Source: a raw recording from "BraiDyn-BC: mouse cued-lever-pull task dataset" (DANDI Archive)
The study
25 water-restricted, head-fixed mice learned over 15 sessions to pull a lever with the right forelimb within 1 s of a tone and hold it for a water drop. The collection links cortex-wide activity to movement and learning.

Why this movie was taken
It is one routine excerpt, not chosen for its content, from training day 2 of an awake male VGluT1-Cre::Ai162 mouse, 110 days old. Excitatory neurons express GCaMP6s; the signal is population calcium, not single cells. Dorsal cortex is seen through intact skull: olfactory bulbs top, visual cortex bottom, left hemisphere left. Left panel: blue-excited fluorescence, fixed contrast. Right panel: blue minus violet dF/F against each pixel's 25th percentile in the clip, -3.8% (black) to +24.1% (white); some blood-flow signal remains on vessels. Nine raw frames (30 per s) are averaged per frame, about 0.3 s, so faster events blur. Clip 0-59.4 s; no spatial scale. Tones (0.2 s): 3.8, 9.1, 15.7, 22.3, 29.0, 36.0, 43.7, 51.9 s; those at 36.0 and 51.9 s led to rewarded pulls (water 36.8, 52.8 s), those at 9.1 and 29.0 s were missed, the rest had too short a pull.

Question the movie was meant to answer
Where and when, if at all, does cortical activity change around tones, lever pulls, licking, water and body movement?

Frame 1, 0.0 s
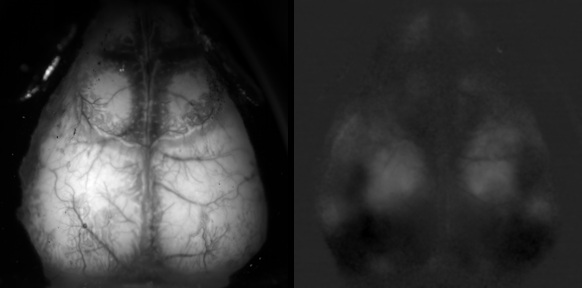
The system is the dorsal cortex of an awake, head-fixed mouse on its second day of learning to pull a lever for water. Excitatory neurons carry GCaMP6s, which brightens as calcium enters during spiking and synaptic drive, so each spot sums many cell bodies and their processes. Calcium outlasts the spikes, so the signal trails activity by a fraction of a second. Sound reaches auditory cortex at the lateral edge, motor cortex helps drive the right forelimb, mainly from the left hemisphere, and somatosensory cortex receives touch and limb feedback. Licking and general arousal can engage wide areas in both hemispheres. The session tests which of these changes follow the tone, the pull or the water.

No tone has yet sounded, but the cortex is not silent. Paired patches a little behind the frontal cortex, on either side of the midline, stand roughly 5% above their low-activity baseline, while posterolateral cortex on both sides sits at or slightly below it. From their position the patches are probably limb and trunk somatosensory cortex, so the mouse may be shifting posture or have just moved; spontaneous bilateral activity could look the same. Frontal cortex and the midline are near baseline. The sharp dark lines are vessels absorbing light.

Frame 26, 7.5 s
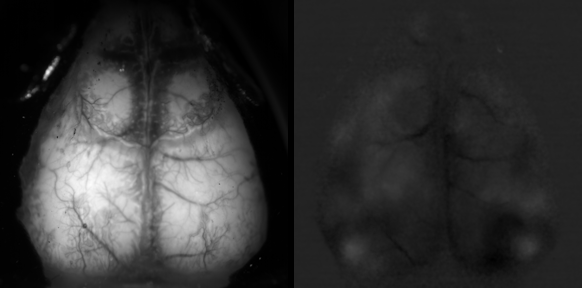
Excitatory populations went through three activations, and only the last followed the tone at 3.8 s. At 1.2 s, before any sound, visual cortex of both hemispheres rose to about 18% above baseline, with a weaker frontal rise, and by 2.4 s nearly all of the cortex had fallen below baseline. At 2.7 s posterior cortex fired again, to about 10% on the left and half that on the right, with medial frontal cortex near 4% and limb cortex still below baseline; it faded by 3.6 s. The mouse neither licked nor pulled, and its body was nearly still during the first burst, so this burst, silence and second burst are probably spontaneous synchronous activity, although arousal was not measured.

After the tone the mouse licked at 4.2–4.4 s and pulled too briefly at 4.4–4.8 s. Frontal motor cortex reached about 6.5% by 4.5 s and was already fading when limb somatosensory cortex stood at 10–11% on both sides at 5.1 s, as limb movement and its feedback would predict. The lack of left dominance suggests whole-body movement rather than an isolated right-forelimb command. At 6.3 s activity had shifted toward lateral cortex and the olfactory bulbs, and by 7.5 s only small posterolateral foci remained. The vessels darkened late, probably delayed dilation rather than neuronal silence.

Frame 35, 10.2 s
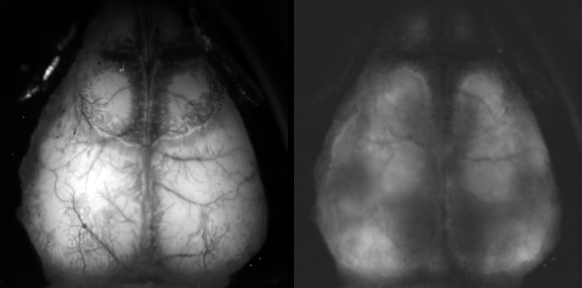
Excitatory populations across both hemispheres activated after the 9.1 s tone, and the mouse did move although the trial was scored as missed: it licked at 9.4–10.0 s and pulled from 10.1 s, just too late. Visual cortex had begun earlier: its paired posterolateral foci grew from 7.5 to 9.0 s, more strongly on the left, so that rise was not caused by the tone and is probably spontaneous or arousal-related.

By 9.3 s, as licking began, frontal motor cortex was weakly up on both sides, at about 3%. Limb somatosensory cortex followed clearly by 9.6 s, before the lever was pulled, and by 10.2 s stood near 9%, with frontal and face cortex near 7%, lateral cortex also up and medial posterior cortex much lower. Auditory cortex did not visibly lead. Licking, preparing the pull and arousal probably all contribute and cannot be separated here. The midline vessel's switch from dark to bright by 9.3 s is too fast for dilation and probably reflects altered blood content as the body moves.

A miss therefore means a late pull here, so it cannot serve as a trial without forelimb movement.

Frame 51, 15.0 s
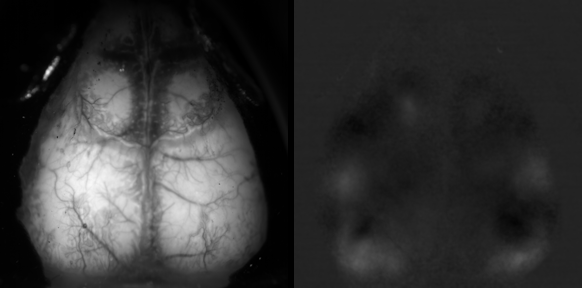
The cortex-wide activation after the missed tone ended in stages, in step with the mouse's actions. Frontal motor cortex faded first, after licking stopped at 10.0 s, while limb somatosensory cortex on both sides peaked near 11% at 10.8 s, as the late pull (10.1–10.9 s) was ending. By 11.7 s limb cortex was declining, as the olfactory bulbs and a band along the right visual cortex stood out; by 12.6 s most of the cortex was near or below baseline. This order, limb cortex then bulbs and lateral cortex then posterior foci, resembles the sequence after the first tone. That favours a repeated movement sequence, licking then pulling with limb feedback, to which arousal may add; the bulbs perhaps reflect sniffing.

Visual cortex then reactivated without a tone, on the left by 13.5 s and on both sides at 14.1 s, while limb cortex stayed quiet and the body was nearly still; this is probably spontaneous. By 15.0 s it was fading, leaving weak paired lateral patches, probably in whisker cortex and possibly driven by whisking. Flanking areas below baseline suggest locally reduced firing, though residual blood signal could contribute.

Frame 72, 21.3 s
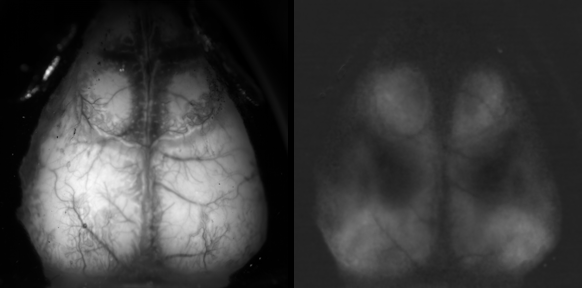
The third tone, at 15.7 s, was followed by the same cortical sequence as the first two, again with licking and a pull. Visual cortex had already risen to about 7% on both sides as the tone sounded. By 16.2 s, after a brief lick at 15.9 s, frontal, face and limb cortex were up by about 4–5%. Limb somatosensory cortex reached 10–11% at 16.8 s, just after the short pull (16.3–16.7 s) and about equally on both sides; it persisted near 8% at 18.0 s, after a second brief pull at 17.2 s, when the olfactory bulbs stood out and lateral visual cortex was low. All three trials so far contain licking and a pull, so movement and its feedback probably dominate, with arousal possible. Midline vessels brightened early again, then darkened, so some early signal there comes from blood.

Separate events followed without a tone. As limb cortex faded, visual cortex rose on both sides, reaching about 15% at 20.4 s, slightly more on the left; medial frontal cortex joined at 20.7 s, near 6%, and visual cortex fell to about 1% by 21.0 s. At 21.3 s a second pulse was under way, with visual cortex near 7% and frontal cortex near 4% on both sides and limb cortex quiet. The mouse neither licked nor pulled and was nearly still, so these pulses are probably spontaneous, resembling the bursts at 1.2 and 2.7 s.

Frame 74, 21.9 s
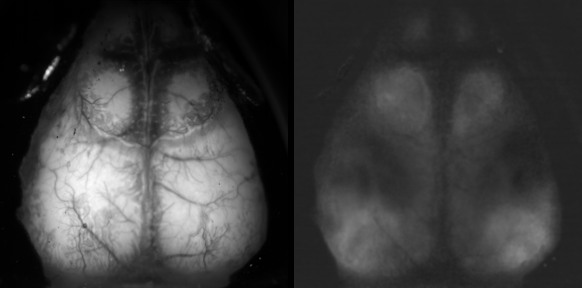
Excitatory populations fired a larger and wider pulse at 21.6 s, with the 22.3 s tone still to come, and it is now subsiding. Visual cortex reached about 20% on both sides, medial frontal cortex about 12% and anterolateral frontal cortex about 10%, while even limb somatosensory cortex rose to 5%. The mouse neither licked nor pulled and its body was nearly still, so neither sound nor task movement explains this; it is probably a spontaneous synchronous discharge across much of the cortex. Tissue motion was far too small to produce it.

By 21.9 s lateral visual cortex stayed at 7–8% and frontal motor cortex at 4–5% on both sides, with medial posterior cortex near 3% and limb cortex below 2%. A fall of more than half within 0.3 s is quick for GCaMP6s, which in other transgenic mice has mean half-decay times of roughly 0.4–0.65 s with wide spread [PMC4177405], so the discharge was probably brief and followed by reduced firing.

Bulb activity, rising weakly without a preceding tone, is of limited value as a tone-response marker; sniffing or spontaneous arousal could explain it, though neither was measured here.

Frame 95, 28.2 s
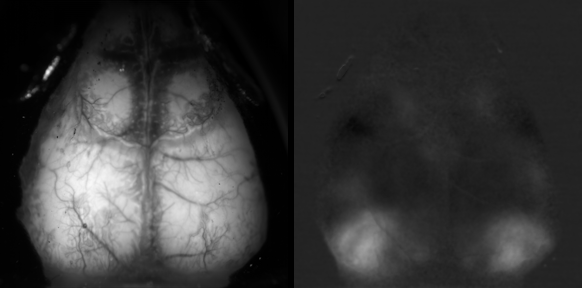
The 22.3 s tone was followed by the familiar sequence for a fourth time, with the orofacial and limb stages clearly separated. Visual cortex had already dropped to baseline at 22.2 s and lay below it at 22.5 s. By 22.8 s, as the mouse licked (22.7–22.9 s), frontal motor cortex stood near 6% on both sides and the lateral strip behind it, probably face somatosensory cortex, was up more on the left. Limb somatosensory cortex was only weakly up then, but reached about 14% at 23.7 s, just after the short pull (23.1–23.6 s), with the olfactory bulbs rising. This fits licking and pull commands followed by limb feedback, yet both hemispheres responded, so whole-body movement or arousal remains likely. A second brief pull at 24.3 s did not visibly slow the decline. The posterolateral edge, near auditory cortex, peaked near 8% at 23.7 s, too late to be simply the initial sound response.

Limb cortex faded through 25.2 s and was near baseline by 26.1 s. Visual cortex then built up more slowly, led by the left, with both sides clearly up by 26.7 s and near 10% on the left and 7% on the right by 28.2 s, while the body was nearly still. Such rises have now preceded several tones; rebound, quiet-state activity or anticipation could explain them.

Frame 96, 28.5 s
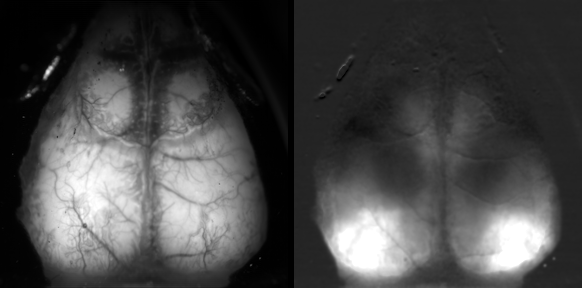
Excitatory populations in visual cortex surged on both sides before the 29.0 s tone, so sound cannot be the trigger. The slow build-up gave way to a jump from about 8–10% to the display ceiling near 24% within one frame, spreading from the lateral foci into the surrounding posterior cortex. Retrosplenial cortex along the midline and medial frontal cortex rose with it, to roughly 4–7%, while limb somatosensory cortex on both sides stayed near baseline.

In other mouse studies, retrosplenial cortex drives secondary motor cortex [PMC5962832], and spontaneous oscillations in visual cortex are shared with retrosplenial cortex [PMC12894671], so this is probably a spontaneous burst through that network; an unseen visual stimulus or anticipation remains possible. The spared limb cortex argues against a uniform brightness artefact, and the slight tissue shift at this moment is too small to account for the rise. No lick or pull was recorded, and limb cortex does not show its usual movement-related response.

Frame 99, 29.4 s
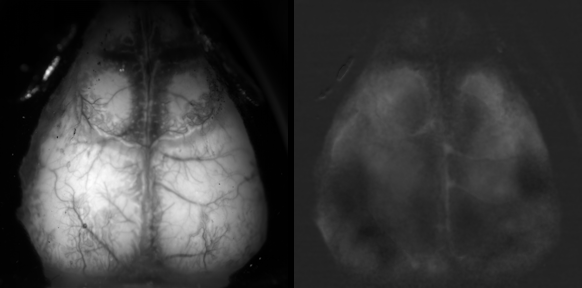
The posterior burst had already collapsed by about half before the 29.0 s tone, so the sound did not end it. Visual cortex on both sides fell from the display ceiling to roughly 12% at 28.8 s, then to about 3% at 29.1 s and near baseline by 29.4 s. Such a drop is quick for GCaMP6s, whose mean half-decay in other transgenic mice is roughly 0.4–0.65 s but varies widely [PMC4177405]; a brief synchronous discharge followed by reduced firing would fit. The olfactory bulbs rose weakly at 28.8 s, again before any tone.

After the tone, excitatory populations in frontal motor cortex and the lateral strip behind it, probably face somatosensory cortex, rose to roughly 4–5% on both sides by 29.4 s, just as licking began; limb cortex rose less, to about 3%. This repeats the opening pattern at 22.8 s, and no pull has yet been made, so the pattern does not require one. Orofacial movement, movement preparation or arousal is more likely. Paired lateral patches, probably whisker cortex, stayed at or slightly below baseline, while midline vessels brightened as after earlier tones, so blood signal may contribute there.

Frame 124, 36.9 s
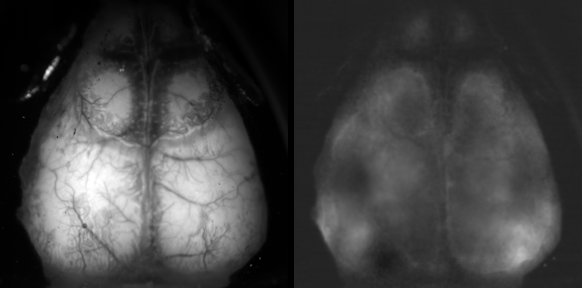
The tone at 29.0 s drew the strongest motor and limb response so far, and the mouse moved although the trial was scored as missed: it licked at 29.4–30.4 s and pulled late, at 30.5–31.4 s. Frontal motor and face cortex rose on both sides during the licking, to about 9% by 30.3 s, while limb somatosensory cortex climbed to about 14% at 30.9 s, during the pull, and fell after release. The bulbs and posterolateral edges rose last, and right lateral cortex stood near 11% at 32.1 s, above the left.

Limb cortex fell to about 3% by 33.0 s, and visual cortex rose on both sides, to about 12% on the left and 6% on the right at 34.2 s. By 35.7 s left visual cortex had dropped to the display floor, so the pre-tone rise does not always last until the tone.

The 36.0 s tone separates early activity from the recorded actions. By 36.3–36.6 s, with no lick and the pull not due until 36.7 s, the posterolateral edges near auditory cortex had reached about 9% on both sides and frontal and face cortex 5–6%, while limb cortex was near 2%. Sound, pull preparation or an unregistered movement could each contribute. By 36.9 s limb cortex stood near 6% on both sides; water arrived only 0.1 s earlier, so this is not a reward response, and left dominance is absent.

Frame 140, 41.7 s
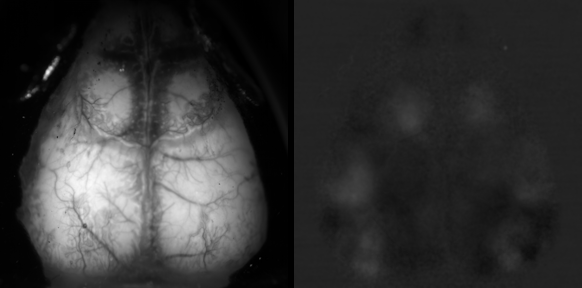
The rewarded trial ran through the usual sequence, with no sign of a response unique to reward. Limb somatosensory cortex peaked near 9% on both sides at 37.2–37.5 s, during the pull (36.7–37.9 s), and was still near 8% at 37.8 s, one second after water, with face cortex near 7% and lateral frontal cortex also active, while visual cortex fell, the left side to about baseline. No lick contact was recorded in this trial, so pulling and posture explain this better than drinking; the missed 29.0 s trial reached higher levels in limb cortex.

Activity then moved into right lateral cortex, probably whisker and neighbouring sensory areas, reaching about 10% by 38.4 s and fading by 39.3 s, with the left side weaker. The missed trial ended similarly at 32.1 s, so this right-sided ending does not mark water. Left-sided whisker or face contact could cause it.

By 40.2 s most of the cortex was near baseline, and right visual cortex dipped below it by 40.5 s. Weak paired medial frontal patches then emerged with left lateral cortex, before the 43.7 s tone and while the body was nearly still, so probably spontaneously or with whisking.

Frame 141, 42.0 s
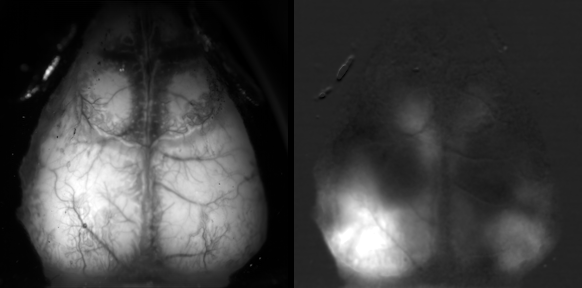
Excitatory populations in left visual cortex fired a burst 1.7 s before the 43.7 s tone, so sound cannot be the cause. From weak posterior foci of about 3% at 41.7 s, the left side reached the display ceiling near 24% within one frame, extending into neighbouring lateral cortex. Right visual cortex rose only to about 9%. The left medial frontal patch strengthened to about 6%, with a fainter strip behind it along the midline, while limb somatosensory cortex on both sides stayed at or near baseline.

This repeats the visual–medial network pattern of 28.5 s, but is far more lopsided. The mouse neither licked nor pulled and its body was nearly still, so it is probably a spontaneous or arousal-linked event; visual input from the right side could favour the left hemisphere, but no stimulus is recorded. Slight tissue motion at this moment is too small to create the rise or its broad, regional asymmetry.

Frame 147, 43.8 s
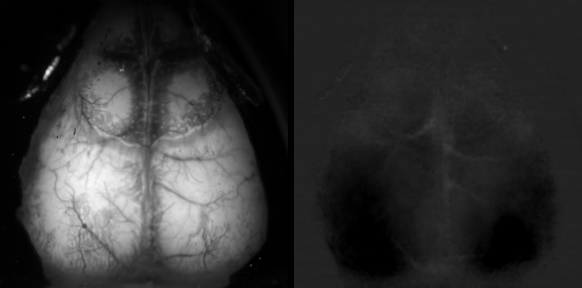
The left-sided burst became slightly more bilateral along the midline as it died away, then gave way to widespread suppression before the tone. By 42.3 s left visual cortex had halved to about 12% and right visual cortex had also eased, while right medial frontal cortex rose from about 2% to 4%, nearing its left partner at about 5%, and right medial posterior cortex roughly doubled to 5%. This brief delay suggests recruitment across the midline, probably through callosal or shared thalamic input.

Excitatory populations then quietened: right visual cortex reached the display floor at 42.9 s and the left by 43.2 s, with most other cortex slightly below baseline. A synchronous silent period is likely. Burst-driven blood inflow may deepen it, although the weaker right side fell first, so blood alone is a poor explanation.

At 43.8 s, just after the 43.7 s tone, frontal and medial cortex returned towards baseline while posterolateral cortex stayed at the floor. Midline vessels brightened again, so this small early rise is not yet clear evidence of a neuronal response.

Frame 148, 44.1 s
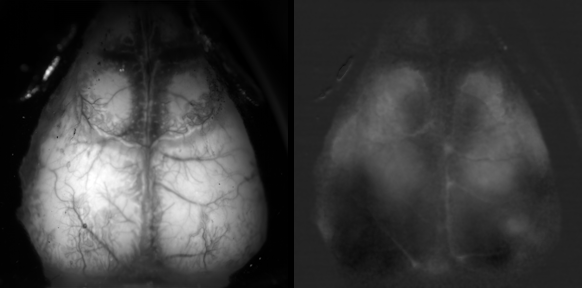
Excitatory populations in anterolateral frontal motor cortex, the face strip behind it and limb somatosensory cortex switched on together on both sides, 0.4–0.7 s after the 43.7 s tone. All rose from near or below baseline to roughly 5–6%, so this is a clearer neuronal response than the faint change at 43.8 s. Licking began at 44.0 s and the lever was pulled from 44.1 s, nearly together, which probably explains why the orofacial and limb stages, separated at 22.8–24.0 s, overlap here. The absence of left dominance again favours whole-body movement or arousal over an isolated right-forelimb command.

Medial frontal cortex, active in the burst before the tone, stays only slightly above baseline, so a different network is engaged. Visual cortex remains largely suppressed, especially on the left, although a small right posterolateral focus has recovered to about 5%. The far left posterolateral edge, near auditory cortex, is only faintly up and does not visibly lead.

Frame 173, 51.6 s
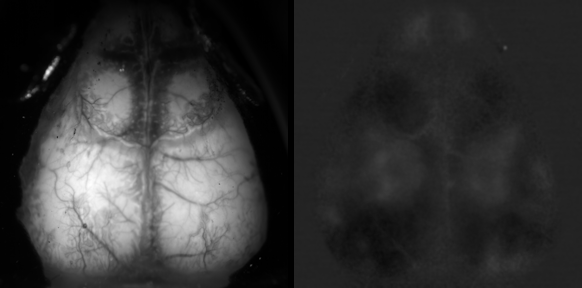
The 43.7 s tone was followed by an unusually prolonged motor and limb activation, matching prolonged action: the mouse licked until 46.1 s and pulled the lever during 44.1–47.1 s, although the trial was scored as too short a pull. Anterolateral frontal and face cortex peaked first, near 10% at 44.4–44.7 s, and declined as licking ended. Excitatory populations in limb somatosensory cortex held 11–14% on both sides from 44.7 to 47.4 s and then fell with the lever's release, to about 9% at 48.0 s, slightly stronger on the left, while the bulbs rose. Sustained limb force and feedback probably held limb cortex up. The left bias could reflect right-limb use, but it came over 4 s after the tone, too late to mark the initial pull command. The midline vessel's bright flare near 46.5 s probably reflects altered blood content during strong body movement.

By 49.2 s limb cortex was near baseline and right visual cortex stood near 6%; it persisted at 50.4 s as the left fell below baseline, reversing the 42.0 s asymmetry. By 51.6 s it had largely faded, while limb cortex and bulbs rose weakly before the 51.9 s tone, so probably spontaneously or with unscored movement.

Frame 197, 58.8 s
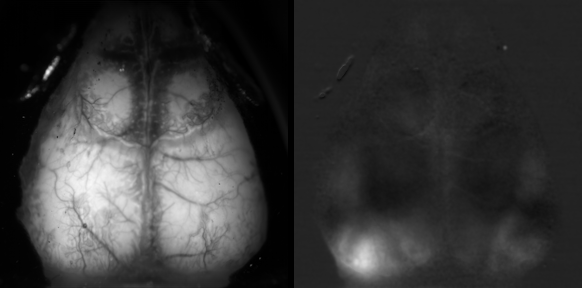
The second rewarded trial drove a strong, prolonged motor and limb response, followed by a left-biased visual burst with no tone. Licking began at 52.2 s and the pull at 52.6 s, both before water at 52.8 s, and limb somatosensory cortex already stood near 9–10% on both sides as water arrived, so this first rise reflects tone, movement or arousal rather than reward. Anterolateral frontal motor cortex peaked near 10% at 53.4 s, within the licking bout (52.2–54.4 s), and eased to about 8% by 54.0 s. In other mice this region is active during both licking and forelimb pulls [PMC10255067], so drinking probably contributes but is not separable. Limb cortex held at 10–12% until the lever was released at 55.3 s, as frontal cortex faded and the bulbs and posterolateral edges rose, then declined to near baseline by 57.6 s.

The right-lateral ending of the first rewarded trial did not recur, which again weakens its link to water. Left visual cortex climbed from below baseline at 57.6 s, over about a second, to a focus near 20% at 58.8 s, the right reaching only about 4%, while limb cortex lay slightly below baseline and the mouse was nearly still. This resembles 42.0 s, with a slower onset, and is probably spontaneous.

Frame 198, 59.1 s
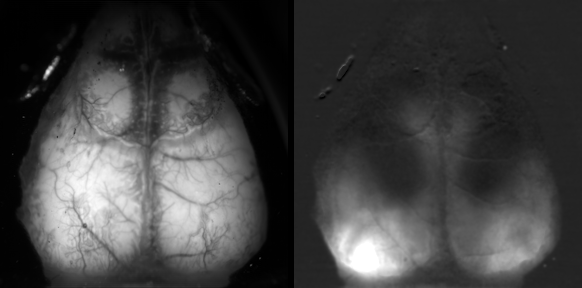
Activity is spreading outward from left visual cortex, 7 s after the last tone and 6 s after water, so neither is a likely direct trigger. The left focus now reaches the display ceiling near 24%, and surrounding posterior and lateral cortex has joined it. Right visual cortex has risen from about 2% to roughly 11%. Retrosplenial cortex and paired medial frontal patches, faint on the left at 58.8 s, stand near 4–5%, while limb somatosensory cortex stays at baseline.

This is another strong engagement of the visual–medial network, after those at 2.7, 20.7–21.6, 28.5 and 42.0 s. Its growth across successive frames favours real spread, probably through cortico-cortical and callosal or shared thalamic connections, and the slight tissue motion is too small to account for it. Quiet limb cortex, and the absence of licking or pulling, again distinguish it from the post-tone motor and limb sequence. It is probably spontaneous or arousal-linked; unrecorded visual input remains possible.

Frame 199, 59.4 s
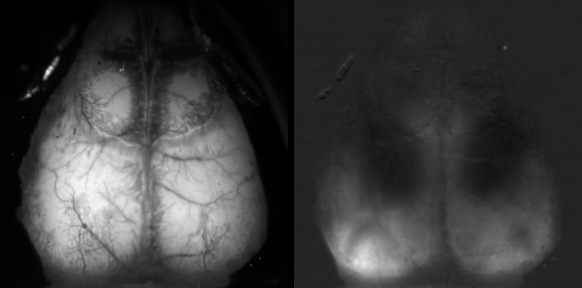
The posterior burst is now subsiding, with excitatory populations in left visual cortex holding on longest. Their core falls from the display ceiling to roughly 20% but stays in place, as does a separate lateral focus, probably a higher visual area. The surrounding posterior cortex drops to about 7%, and right visual cortex to about 6%, with a distinct dip in its lateral part. As at 42.9 s, the weaker right side is fading early. The medial frontal patches persist weakly, while suppression spreads forward and sideways around limb somatosensory cortex on both sides, probably through reduced drive or local inhibition, though blood signal may contribute.

Across the clip, the motor and limb sequence followed every tone, but every tone was also followed by a pull and all but one by licking, so it tracks these actions whether or not the trial counted. Visual bursts arise independently, mostly while the body is still. No reward-specific or isolated right-forelimb response is clear.

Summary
Excitatory neurons across the mouse's dorsal cortex showed two broad patterns, reported by GCaMP6s calcium that trails spiking. After every tone, activity rose in frontal motor, face and limb somatosensory cortex on both sides. Frontal and face cortex rose around licking (22.8, 30.3, 44.4, 53.4 s); limb cortex usually peaked 1–2 s after the tone, at roughly 9–14%, during or just after the pull (10.8, 16.8, 23.7, 30.9 s), often followed by the olfactory bulbs and lateral edges. Responses lasted longest when the lever was held longest, after the 43.7 and 51.9 s tones, and limb cortex fell when it was released.

Between these responses, visual cortex built up or burst while limb cortex was mostly quiet, at 1.2, 2.7, 20.4, 21.6, 28.5, 42.0 and 59.1 s. Most of these bursts also engaged medial frontal cortex, probably through cortico-cortical or thalamic links. Posterior cortex then often fell to or below baseline, most clearly at 2.4 and 42.9–43.2 s.

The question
The movie answers this partly. Cortical activity clearly changes after tones, and it follows movement: in 2 s averages, frontal and limb cortex rose and fell with the body-movement sensor (correlations about 0.8), whereas visual cortex did not (about 0). Every tone, including the two scored as missed (9.1 and 29.0 s), was followed by a pull, and all but the 36.0 s tone by licking, so no trial isolates the tone. In another mouse, licks and pulls made without a tone gave a similar frontal and limb rise, so movement alone probably suffices. The best hint of an earlier response is at 36.3 s: the posterolateral edges near auditory cortex and frontal cortex were up before the pull and without a recorded lick. On other trials auditory cortex did not visibly lead.

Licking and pulling overlap too much to be fully separated. There is no early left dominance, so an isolated right-forelimb command is not seen. Two rewarded trials show no consistent reward response: limb cortex was already rising as water came, only the second included recorded licking, and the right-lateral ending of the first also followed a missed trial (32.1 s). Averaging over 0.3 s blurs fast events.

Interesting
First, the visual bursts come mostly while the mouse is still and have no identified trigger. The same mouse, resting without tones a week later, showed a dozen posterior rises above 10% in one minute, so the task is not needed. They could be quiet-state activity; brief flashes above 10% also occur as epileptiform events in some GCaMP6 lines, though usually further forward and symmetric [PMC5604087]. I am confident they are not task responses, but not of their cause. Recording pupil, face and electrical activity in darkness and light would test it.

Second, the bursts at 2.7, 42.0 and 59.1 s were led by left visual cortex and partly recruited the right, while at 49.2–50.4 s the right stayed active alone. Callosal spread or unequal visual input could explain this. I have moderate confidence in the asymmetry and low confidence in its cause. Longer recordings, covering each eye, and silencing one side would help.

Third, midline vessels brightened soon after tones, visible at 44.1 s and strongest at 46.5 s, in step with body movement, before darkening. Changed blood content is likelier than small sideways motion; I am sure it recurs, but doubt it is neuronal. Separate violet-channel traces and GCaMP-negative mice would distinguish these.

